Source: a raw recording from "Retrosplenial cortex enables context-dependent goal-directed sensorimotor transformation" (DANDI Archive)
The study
Thirsty head-fixed mice learn to lick for water within 1 s of a 3 ms whisker deflection, but only while one of two background noises plays (alternating every 20 trials); licking after a 10 ms tone is always rewarded. The authors ask how context changes the flow of cortical activity from sensation to movement.

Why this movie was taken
One of many sessions, not chosen for its content, so it may be uneventful. Awake male mouse RD039; GCaMP6f in layer 2/3 excitatory neurons (line inferred), brighter meaning more population calcium. One widefield dF/F panel of left dorsal cortex through the skull; single cells are not resolved. Anterior right, lateral up, midline along the bottom; the top right corner is outside the brain and can flicker. Approximate atlas positions (x, y %): whisker S1 (36,42), whisker S2 (34,26), whisker M1/M2 (70,81), retrosplenial (43,90). 200 frames, 0.15 s each (15 raw frames averaged), 0-29.85 s; smoothed; each pixel's 25th percentile subtracted; black -2.1%, white +3.8%. No haemodynamic, motion or bleaching correction. Pink noise (whisker rewarded): whisker deflections at 2.9, 13.4 and 20.8 s, tone at 29.4 s; no lick response recorded to any. Other movements are not listed.

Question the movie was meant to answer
Does cortical fluorescence change around the stimuli or at other times, and where and when?

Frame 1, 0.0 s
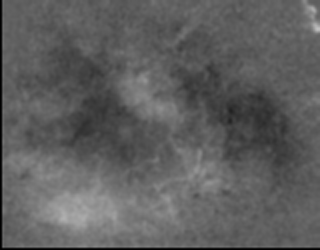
The system is the left dorsal cortex of an awake, thirsty mouse, where GCaMP6f in layer 2/3 excitatory neurons reports pooled calcium entry, which rises as local populations spike. A whisker deflection normally travels through brainstem and thalamus to whisker S1, then spreads within tens of milliseconds to whisker S2 and, through long-range connections, to whisker motor cortex. When the mouse decides to lick, frontal and tongue-jaw motor areas usually join in. The experiment asks whether background noise changes that flow; here pink noise makes whisker deflection rewarded, yet no lick response followed any stimulus, so sensory activity might appear without the licking that often dominates the map.

About 3 s before the first deflection, the cortex is already unevenly active. Calcium is relatively high in posteromedial cortex, probably retrosplenial and medial visual areas, and in a weaker strip just anterior to the whisker S1 and S2 sites. It is lower in anterolateral frontal cortex and in a band behind and medial to whisker S1. This probably reflects ongoing spontaneous or behavioural-state activity, since no stimulus has been given. Fine branching lines follow surface vessels, so blood volume or slight motion also contributes, and one frame cannot show whether the pattern is rising or fading.

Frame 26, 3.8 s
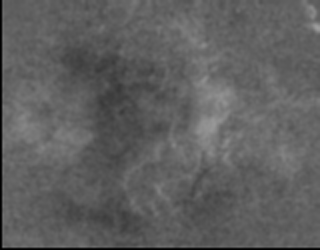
Cortical activity kept reorganising before the whisker moved, and the largest event of this interval preceded the first deflection. Anterolateral sensorimotor cortex, the region low at 0.0 s, fired in two pulses, at 0.15-0.3 s and more strongly at 0.6-0.75 s, when it rose by about 3% with extensions toward lateral and frontal cortex; by 1.1 s this had gone. The rapid reversals fit brief population bursts, perhaps tied to forelimb or face movement, though no movement record confirms that. Activity then favoured posteromedial cortex and, by 2.1-2.5 s, a posterior, probably visual, region, which began to collapse just before the deflection.

After the deflection at 2.9 s, whisker S1 rises only weakly, by about 0.5% at 3.0-3.2 s, and whisker S2 and M1/M2 show no clear partner. That is the right place and time for a thalamic volley, but spontaneous changes of this size are common here. A small focus near tongue-jaw S1 is faint when the deflection arrives, stands out at 3.15 s and broadens by 3.45 s, when whisker S1 has already faded. The stronger pre-stimulus bursts at nearly the same place make spontaneous activity equally plausible. Paired light-dark vessel edges suggest motion contributes locally.

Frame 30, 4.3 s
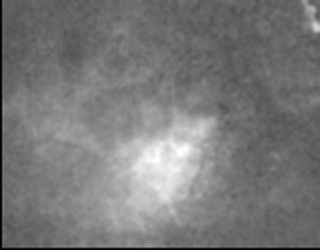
Medial sensorimotor cortex produces a strong population burst, larger than the weak rise at 3.8 s. The broad activity anterior to whisker S1 first shrinks to a small focus, while posteromedial cortex, probably retrosplenial, rises weakly by 4.1 s. Within the next 0.15 s, calcium climbs from there into cortex medial and anterior to whisker S1, and by 4.3 s it is concentrated there, about 3% above its level 0.3 s earlier. This order suggests a posterior-to-anterior shift, but separate areas recruited at different times would look similar.

By rough atlas position, the active cortex is probably hindlimb, trunk and forelimb S1 with adjoining motor cortex. The burst begins about 1.2 s after the deflection, and whisker S1 and S2 share only a weaker, broad rise of 1-1.5%, so it does not look like a direct whisker response. A limb or postural movement is a plausible cause, and the tissue outside the brain shifts slightly just as the burst begins; spontaneous activity could do the same. Such a fast, local rise favours neuronal calcium: in a GFP mouse from the same study, the same region never gained more than about 1.3% in 0.3 s.

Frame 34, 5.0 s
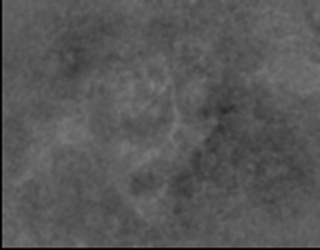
The burst in medial sensorimotor cortex ends, and the population returns to about its baseline by 5.0 s. Activity stays strong through 4.7 s, contracting from its anterior and medial edges toward a core medial and anterior to whisker S1, with a narrow anterolateral extension. Calcium then drops steeply by 4.8 s and the burst is gone 0.15 s later. GCaMP6f typically clears over a few hundred milliseconds, so synchronous firing probably stopped around 4.6-4.7 s, and the local cells restored low calcium by pumping and buffering.

The activity does not travel onward into whisker M1/M2; frontal cortex darkens slightly instead. Only faint activity remains posteriorly and around whisker S1, too weak to call a whisker response. The brief, regional time course fits a short limb or postural movement, though this remains a guess. The slight dip below baseline in and anterior to the burst site could be reduced firing or increased blood absorption.

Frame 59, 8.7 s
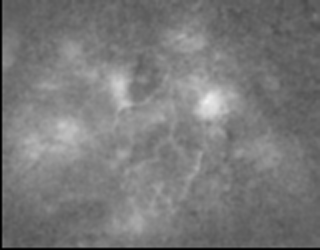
Medial sensorimotor cortex first falls well below baseline where the 4.3-4.7 s burst occurred, so the slight dip at 5.0 s was the start of a larger one. It is deepest at 5.6 s, about 1 s after the burst, and mostly recovers by 6.9 s. That delay and the dark vessel branches fit increased blood flow absorbing light after activity, though reduced firing could contribute. Posterior, probably visual, cortex meanwhile shows separate active foci.

Activity then rises in and just anterior to whisker S1 by 6.2 s and extends anteromedially by 6.9 s, with weaker retrosplenial and medial frontal involvement, before largely subsiding by 7.5 s. With no stimulus since 2.9 s, this is not an evoked response; self-generated whisker or face movement is plausible but unrecorded.

By 8.7 s, cortex recruits discrete populations near whisker S1, in anterolateral sensorimotor cortex and posteriorly. Whisker S1 therefore reaches stronger activity spontaneously than after the deflection, so its activation alone cannot identify a sensory response.

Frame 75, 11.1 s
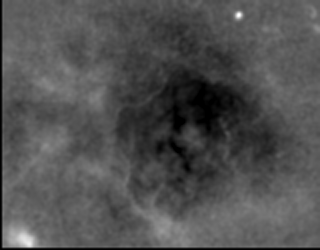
Sensorimotor cortex produces two bursts with no stimulus since 2.9 s, then falls far below baseline. The 8.7 s foci fade by 9.2 s. At 9.4 s calcium rises along an oblique band from anterolateral sensorimotor into frontal cortex, then drops below baseline there by 9.9 s. Between 9.9 and 10.2 s a stronger burst fills medial cortex, including the site active at 4.3-4.7 s, and by 10.7 s it has dimmed, lingering mainly posteromedially.

A real movement probably accompanies this second burst. At its onset, within one frame, the posteromedial corner and fine posterior vessel lines brighten, a spot appears near the lateral edge, and the tissue outside the brain changes. The corner and vessel lines light up in the same way whenever this mouse licks for water in another session, and the corner also brightens with licking in a GFP mouse, so this corner light is optical rather than retrosplenial calcium. The mouse therefore probably made a brief lick-like or postural movement. The medial burst is too fast and local to be explained by displacement alone.

At 11.1 s the dip covers both burst sites, with dark branching lines. Blood inflow fits, as after the earlier burst, but the 9.9 s fall is fast enough that reduced firing may contribute.

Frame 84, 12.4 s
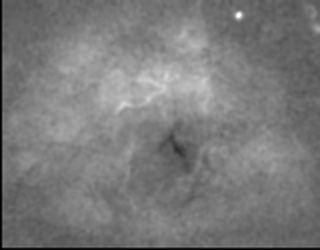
Medial sensorimotor cortex sinks further below baseline after the 10.4 s burst, reaching the display floor across the burst site by 11.4-11.7 s. A trough about 1 s after activity repeats the sequence that followed the 4.3-4.7 s burst, strengthening the case for blood inflow absorbing light. Dark vessel branches also extend into posterior cortex, and one in the burst site outlasts the surrounding recovery.

Most of the dip lifts between 11.7 and 12.1 s. Renewed firing may add calcium signal, but the speed does not show it: in a GFP mouse from the same study, fluorescence can recover by more than 1% in 0.3 s without any calcium indicator. By 12.3-12.4 s cortex in and just anterior to whisker S1 has risen above baseline, with weaker lateral, posterior and frontal increases. The next deflection comes at 13.4 s, so this is not evoked; a state change or unrecorded movement is possible. The bright vessel line there suggests local motion or vessel change.

The posteromedial corner light fades gradually, as expected if it follows the movement at 10.1 s, while the far lateral spot persists unchanged.

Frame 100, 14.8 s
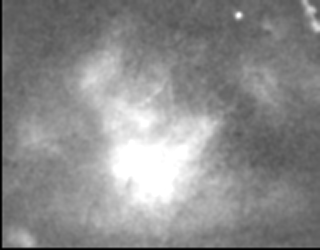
The second deflection, at 13.4 s, is followed by a clear candidate whisker response. The rise just anterior to whisker S1 fades by 13.2 s, and then, while sensorimotor cortex around and anterior to it sinks below baseline, a small population lights up at the whisker S1 site from 13.5 s, peaks about 1% above its surroundings at 13.7-13.8 s and has mostly gone by 14.1 s. That fits a brief thalamic volley better than anything after the first deflection. A neighbouring posterior focus was already present at 12.9 s, so only the S1 focus is new. S2 and whisker motor cortex show no clear partner, and one trial cannot exclude coincidence.

By 14.4 s calcium rises again across lateral sensory cortex, including S1 and its surroundings. From 14.6 s medial sensorimotor cortex bursts, passing the display range by 14.8 s and extending through S1 toward S2, with a weaker anterolateral frontal patch. Tissue outside the brain shifts at 14.6 s, together with the burst, and the posteromedial corner brightens again by 14.8 s, so a movement probably accompanies it. Such large, rapid recruitment resembles the 4.3 s burst, also a little over 1 s after a deflection, but the unstimulated 10.4 s burst argues against requiring a stimulus.

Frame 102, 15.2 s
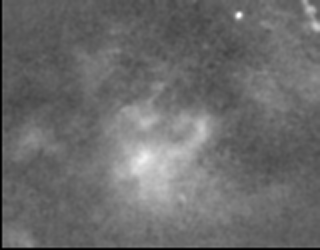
Sensorimotor cortex shuts down most of its large burst within about 0.3 s, as synchronous firing probably stops and cells pump and buffer calcium back down. The sharpest visible fall comes between 14.8 and 15.0 s, although clipping at 14.8 s hides the true peak. Lateral cortex near S2 quiets early, while activity lasts longest in a core medial to whisker S1, an anterolateral arm, and a weak focus at the anteromedial edge of whisker S1.

The 4.3-4.7 s burst also shrank to a medial core with an anterolateral arm, so the same sensorimotor network was probably recruited again, perhaps for a repeated limb or postural movement. Activity does not move on into whisker M1/M2, and the anterolateral frontal patch fades too, giving no sign of a growing lick-related motor response.

The burst site remains above baseline, so the delayed dip seen after earlier bursts has not begun there.

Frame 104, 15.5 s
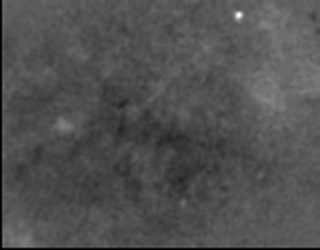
Medial sensorimotor cortex completes its shutdown and starts to dip below baseline. The anterolateral arm and the focus beside whisker S1 largely disappear by 15.3 s, leaving only the medial core, and 0.15 s later that core is near or slightly below baseline. Its surroundings, especially anteriorly, are darker still. The areas that quieted first therefore dip first, while residual calcium in the longest-active core probably offsets the loss of signal there.

The dip begins about 0.7 s after the 14.8 s burst, close to the timing after the 4.3-4.7 s burst. Short dark segments near whisker S1 could be vessels filling with blood, but the fast fall is mainly calcium clearance, and reduced firing may contribute.

Anterolateral frontal cortex keeps a weak elevation rather than fading completely, but does not grow, so lick-related recruitment remains unsupported. A small posterior focus, probably in visual cortex, stands out at 15.5 s; its meaning is unclear.

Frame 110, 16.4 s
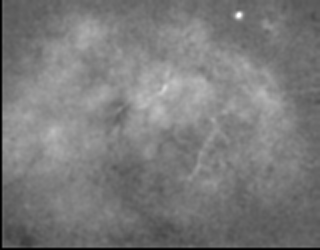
Medial sensorimotor cortex reaches its post-burst trough at 15.8 s, about 1 s after the 14.8 s burst. This is the third burst followed by a dip at that delay. The dark area covers the burst site and resolves into branching vessels, strong evidence that dilating vessels and added blood absorb much of the light, though reduced firing may contribute.

While that site is still dark, calcium rises around it. By 15.9 s activity appears in an oblique posterolateral strip, a focus anterior to whisker S1 and an anterolateral frontal arc. Posterior, probably visual, cortex joins by 16.1-16.2 s, and by 16.4 s most of the cortex is moderately elevated, with the burst site recovering last. Such widespread recruitment, 3 s after the deflection, suggests a change in arousal or movement rather than a whisker response. The frontal arc now grows, but as part of this broad rise. A dark vessel lies at the whisker S1 site, so small signals there need caution.

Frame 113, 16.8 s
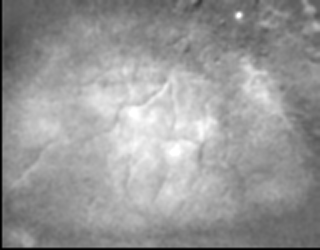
Medial sensorimotor cortex moves from its post-burst trough into another strong burst, this time on top of a cortex-wide rise. By 16.5 s calcium is higher almost everywhere, and posteromedial cortex, probably retrosplenial, brightens along the midline. Activity then strengthens around and anterior to whisker S1, and by 16.8 s it concentrates in medial sensorimotor cortex, with intense foci at the anteromedial edge of whisker S1 and further medially. Posterolateral cortex is already easing. A posteromedial rise also preceded the 4.3 s burst, so this order may recur.

Sharp light-dark vessel edges appear at 16.6 s, together with changed texture outside the brain, and the posteromedial corner brightens again at 16.8 s, as at 10.1 s. They suggest slight brain displacement during a body movement, and make the brightest foci less certain. The broad rise starts before the displacement is detectable, but its size and speed do not prove calcium, since a GFP mouse in the same study brightens across the cortex about as much and as fast when it moves. The extra rise in the medial core, about 1% beyond the cortex as a whole, is stronger evidence of firing. Whisker M1/M2 rises only modestly, and the anterolateral frontal strip persists without spreading medially, so this resembles movement or arousal more than lick preparation.

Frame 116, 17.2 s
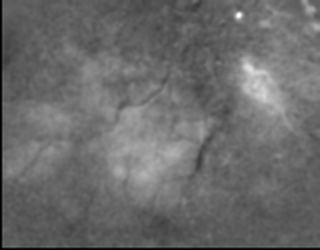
Sensorimotor cortex peaks at 16.8-17.0 s and then shuts down, while an anterolateral frontal patch stays bright. At the peak, foci at or beyond the display range spread along the anteromedial edge of whisker S1 and into neighbouring medial cortex, and lateral and posterior cortex rise too. By 17.1 s cortex lateral and anterior to the core has dropped sharply. By 17.2 s only a modest medial core remains, with small posteromedial foci. As in earlier bursts, the surround quiets first, fitting loss of synchronous firing followed by calcium clearance.

The anterolateral frontal patch instead stays almost as bright as at the peak, at about 2.3%. GCaMP6f would largely have decayed, so its neurons may keep firing; by position, orofacial motor circuits are possible. An optical cause is at least as plausible, because the patch has sharp edges near the brain margin, appeared with the displacement, and a GFP mouse has a similar patch near that margin that brightens and darkens with movement.

Vessel edges switch from bright to dark, suggesting further brain displacement, although the broad dark vessel anterior to the core may also be filling with blood.

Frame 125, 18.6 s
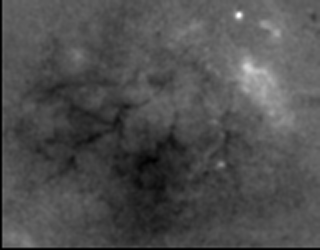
Local sensory populations fire in turn before a brief, broad burst, while the anterolateral frontal patch stays bright. As the medial core fades, a compact focus lights up just behind whisker S1 at 17.4 s, weakening by 17.7 s as another appears medial to it. No stimulus has come since 13.4 s, so self-generated whisker movement or spontaneous firing is plausible. Compact foci therefore arise here without a deflection, but this one sits clearly behind the 13.7 s focus, so it weakens the case for an evoked response only a little.

By 18.0 s calcium rises across sensorimotor, lateral and posterior cortex, then falls within about 0.3 s. Vessel edges are sharp at 17.9 s, so movement may contribute to so broad a change. A small population behind S2 outlasts it briefly. By 18.6 s the medial core has sunk well below baseline, and dark vessel branches reach through the S1 region into posterior cortex, fitting blood inflow summed from the 17.0 and 18.0 s bursts.

The frontal patch peaks at about 3% with the 18.0 s burst and falls from 18.2 s, reaching about half by 18.6 s. It therefore follows the broad event as well as outlasting the earlier one. Sustained orofacial motor firing is possible, but licking is unlikely: the corner and posterior vessel lines that mark licking in another session of this mouse are not lit here.

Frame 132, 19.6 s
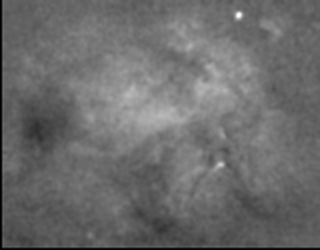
Sensorimotor cortex passes through its post-burst trough and then re-recruits, led by the whisker S1 neighbourhood. The medial burst site is darkest at 18.8-18.9 s, 0.8-0.9 s after the 18.0 s burst, in keeping with the earlier delays. During that trough, a small population just anterior to whisker S1 lights up at 18.8 s. Calcium rises at about the whisker S1 site by 19.2 s, then across S1 and anterolateral sensorimotor cortex, and by 19.5 s favours the anteromedial edge of S1. No deflection has occurred since 13.4 s, so self-generated whisker or face movement is plausible, as is a spontaneous change of state. The medial core recovers only to near baseline.

Posterior, probably visual, cortex darkens into a rounded patch at 18.9 s that slowly shrinks. It is smoother than the earlier vessel branches, so reduced firing may add to blood absorption.

The frontal patch, already halved, fades slowly from about 1.3% to 0.9% and merges into the broader arc by 19.6 s. GCaMP6f alone would clear faster, so either firing tapers off or a slow optical change at the brain margin is settling; the movie does not separate them.

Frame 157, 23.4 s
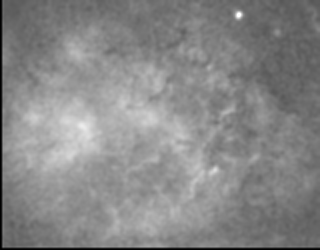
Around the third deflection, at 20.8 s, the largest change is in posterior, probably visual, cortex. It was dark at 19.6 s, flickered up at 19.8-20.0 s, and rises from about -0.2% at 20.6 s to 1.6% at 20.9 s. Part of this rise falls within the frame containing the deflection, so it probably began too early to be a simple response; arousal or visual input could drive it.

Cortex from whisker S1 to its anteromedial neighbours is already strongly active at 20.3 s, yet at 20.9 s a compact focus stands out at the whisker S1 site, within about 2% of the field of the 13.7 s focus, as expected from a thalamic volley. It rises only about 0.4% above its surroundings, less clearly than at 13.5 s. Whisker S2 and M1/M2 show no distinct partner. The focus has gone by 21.5 s. Taken singly it could be coincidence, but S1 rises locally just after all three deflections, which chance would rarely produce.

Posterior activity then holds near 1.5%, peaks in two foci near 22.8 s and remains high at 23.4 s, far outlasting earlier bursts. Meanwhile cortex anterolateral to S1 dips at 22.2 s around a dark curved vessel, fitting blood inflow, then recovers.

No large medial burst follows 1-1.5 s after this deflection, weakening the earlier suggestion of a delayed movement.

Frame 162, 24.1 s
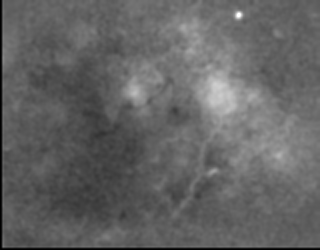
Cortical activity switches from posterior to anterolateral populations. The posterior, probably visual, elevation that had lasted almost 3 s still holds at 23.6 s, then mostly collapses by 23.9 s. As it falls, anterolateral sensorimotor cortex ignites within about 0.15 s, at 23.7 s. Nothing clearly travels across the cortex between them, so this looks like separate recruitment, perhaps a change of state. Activity then extends into anterolateral frontal cortex by 23.9-24.0 s and contracts to its core by 24.1 s. The oblique band at 9.4 s was similar, so a repeated forelimb or orofacial movement is plausible, though unrecorded; this is about 3 s after the deflection.

Cortex behind and medial to whisker S1 sinks to or slightly below baseline by 24.1 s. The dark zone is smooth, with few vessel branches, and is deepest beside rather than within the former posterior foci, so reduced firing may contribute along with blood inflow.

A compact focus brightens just anterior to the whisker S1 site at 24.1 s, again without a stimulus.

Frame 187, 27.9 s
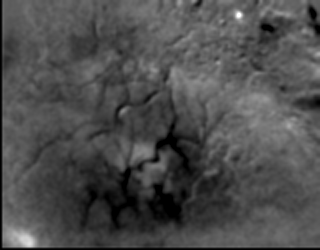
Sensorimotor cortex passes from ordinary shifting activity through one more medial burst into what is probably a large, sustained body movement. The focus near whisker S1 at 24.1 s gives way by 24.8 s to broad activity across S1 and its anteromedial neighbours, while the frontal activity fades; anterolateral sensorimotor and frontal cortex flash again briefly at 25.1 s. Medial cortex, the recurrent burst site, then bursts at 25.5-26.0 s, reaching about 2.5%, and the tissue outside the brain shifts slightly with it.

From 26.3 s, just after that burst, paired light-dark vessel edges appear across the whole cortex and strengthen to a maximum at 26.9 s, while the tissue outside shifts too, so the head or implant probably moved; a smaller shift persists at 27.9 s. The burst thus precedes the large displacement, in keeping with the suspected limb or postural role of this cortex. Medial cortex stays bright between vessels during the movement, though displacement makes calcium readings uncertain.

By 27.2-27.3 s medial vessels become solidly dark and surrounding cortex sinks. At 27.9 s these remain dark while many lateral edges weaken, so blood inflow probably adds to displacement. The last deflection was at 20.8 s, so this is not a whisker response. The posteromedial corner brightens during the movement, as at 10.1 s, so it is probably optical rather than retrosplenial.

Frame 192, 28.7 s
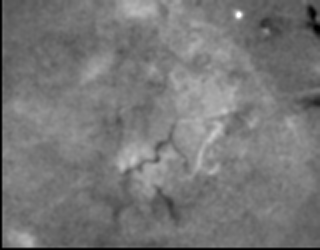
Cortex recovers from the movement in two steps: the head or implant settles first, then the blood-related dimming clears. Between 28.1 and 28.2 s the fine paired vessel edges and the shifted texture outside the brain largely disappear, so the displacement mostly reverses. The medial vessels stay dark after that and fade only gradually through 28.7 s. This delay supports the earlier reading that added blood, not displacement alone, darkened them, and it now probably drains as the vessels narrow.

Tissue between these vessels stays elevated throughout, and a focus on its posterolateral side, medial to whisker S1, strengthens by 28.7 s. GCaMP6f would largely have decayed since the movement began, so some medial sensorimotor neurons probably keep firing, though fading absorption also adds light. Cortex anterior to whisker S1 and S2 brightens too. A curved bright line there follows a vessel, so it is not neuronal. The tone has not yet sounded, so this is recovery or spontaneous activity rather than a tone response.

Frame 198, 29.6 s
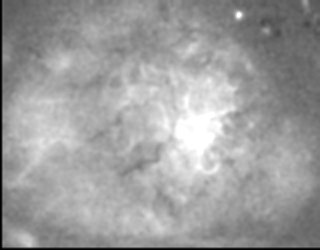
The cortex brightens almost everywhere at once just after the tone at 29.4 s. Between 29.4 and 29.6 s fluorescence rises by about 0.8% overall and by 2.4% in medial sensorimotor cortex, while a compact population well anterior to whisker S1, near tongue-jaw S1, passes the display range. A tone-triggered orienting or arousal response is plausible, and a movement could do the same: the posteromedial corner, lit in this mouse during licks and movements, begins to brighten. The broad part alone does not prove calcium, because a GFP mouse in the same study brightens as quickly, but the medial rise is too fast and local for that. The case for a purely auditory cause is limited: the anterior population was already high from 28.9 s, before the tone, as was posterior cortex. A small posterolateral focus appears too, but its identity is uncertain. Whisker M1/M2 rises only modestly, in keeping with no recorded lick.

Before that, medial sensorimotor cortex stops firing after 28.8 s and sinks below baseline by 29.1-29.4 s, with its vessels darkening again, so the blood drainage inferred at 28.7 s was at best temporary. The dip lifts within 0.15 s while the main vessel stays faintly dark, so renewed neuronal calcium probably outweighs lingering blood absorption.

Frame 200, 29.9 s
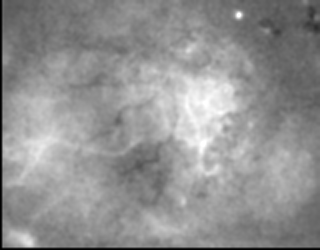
The cortex-wide recruitment after the tone peaks by 29.7 s and then subsides, while anterior sensorimotor cortex stays active. Its core first spreads laterally and medially, with a modest rise in medial frontal cortex. By 29.9 s calcium has fallen over most of the cortex: the core drops mostly back within the display range, and its strongest remaining activity lies in its lateral part. A weaker posterior, probably visual, elevation also remains. Synchronous firing probably stopped over much of the cortex, leaving calcium to clear.

Medial sensorimotor cortex falls back toward baseline, reaching it around its dark vessels. This supports the view that renewed calcium had only masked lingering blood absorption; a new dilation need not be invoked so soon.

The brief, widespread rise fits orienting, arousal or movement after the tone. The posteromedial corner and posterior vessel lines brighten as they do during licking in another session of this mouse, but more weakly, so a small movement is likely and a full lick bout is not. The pre-tone start of the anterior activity leaves the cause open. Frontal activity fades rather than building toward a lick, although recording ends only about 0.6 s after the tone. Across the movie, large unstimulated bursts outweigh the small whisker S1 responses.

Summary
Layer 2/3 excitatory neurons take in calcium when they fire, so GCaMP6f shows which populations of left dorsal cortex are active together. Blood and small displacements also alter the light. This cortex was never quiet. Anterolateral sensorimotor cortex burst at 0.2-0.8 s, before any stimulus. Medial sensorimotor cortex, probably limb and trunk areas, burst at 4.3-4.7, 10.1-10.7, 14.6-15.2, 16.8-17.0 and 25.5-26.0 s, and joined broader rises at 18.0 and 29.6 s. Most bursts collapsed within a few hundred milliseconds as calcium cleared, and the site often then dimmed below baseline, with dark vessels suggesting blood inflow. Whisker S1 and its neighbours also became active without stimulation, for example at 6.2, 17.4 and 19.2 s. Posterior, probably visual, cortex rose at 20.7-20.9 s, stayed elevated to 23.6 s, then gave way to anterolateral cortex. Vessel-edge shifts from 26.3 to about 28.1 s indicate displacement, probably from body movement. A widespread rise peaked at 29.6-29.7 s, just after the tone.

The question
Yes, mostly at times unlinked to the stimuli. The largest changes lie in medial and anterolateral sensorimotor cortex (0.6, 4.3, 10.2, 14.8, 16.9 s). Small rises at whisker S1, 0.4-0.8% above its surroundings, follow all three deflections within about 0.1-0.3 s (3.0, 13.5, 20.9 s). Each alone could be chance, but together they exceed nearly all random sets of three times in this clip (about 0.4% match), and the same mouse shows a rise of similar size at the same site when it licks correctly. A small sensory response without licking is therefore likely; S2 and whisker motor cortex show no distinct partner. The tone is followed by a broad rise at 29.6 s, strongest medially, that had partly begun earlier and came with signs of movement. Three deflections, one tone, no recorded lick and one context cannot show contextual effects.

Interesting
1. Medial sensorimotor cortex dims about 1 s after bursts (5.6, 11.4-11.7, 15.8, 18.8 s), often along branching vessels. This probably reflects neurovascular coupling, with reduced firing possibly contributing. A GFP mouse from this study shows dips as deep, so blood alone could suffice, as other GFP imaging also warns (PMC12119086). Confidence is fairly high for a blood contribution and low for its share. Green reflectance imaging in this mouse would measure it.

2. The same medial population bursts repeatedly, rising 0.8-2% beyond the cortex as a whole within 0.3 s, against at most 0.5% in the GFP mouse, so calcium probably dominates. The tissue outside the brain shifts with several bursts, and the 10.2 s map resembles that of licking in another session of this mouse (correlation 0.8). A recurring movement pattern is likely; which movement is unknown. Synchronised body and tongue video with burst-triggered averages would test this.

3. An anterolateral frontal patch stays bright from about 16.6 to 18.3 s, then fades slowly, while medial cortex rises and falls. Sustained orofacial activity is possible, but licking is unlikely because its optical marks are absent, and a similar patch near the brain margin changes with movement in the GFP mouse. Confidence that it is neuronal is low. Jaw video with two-photon imaging there would decide.

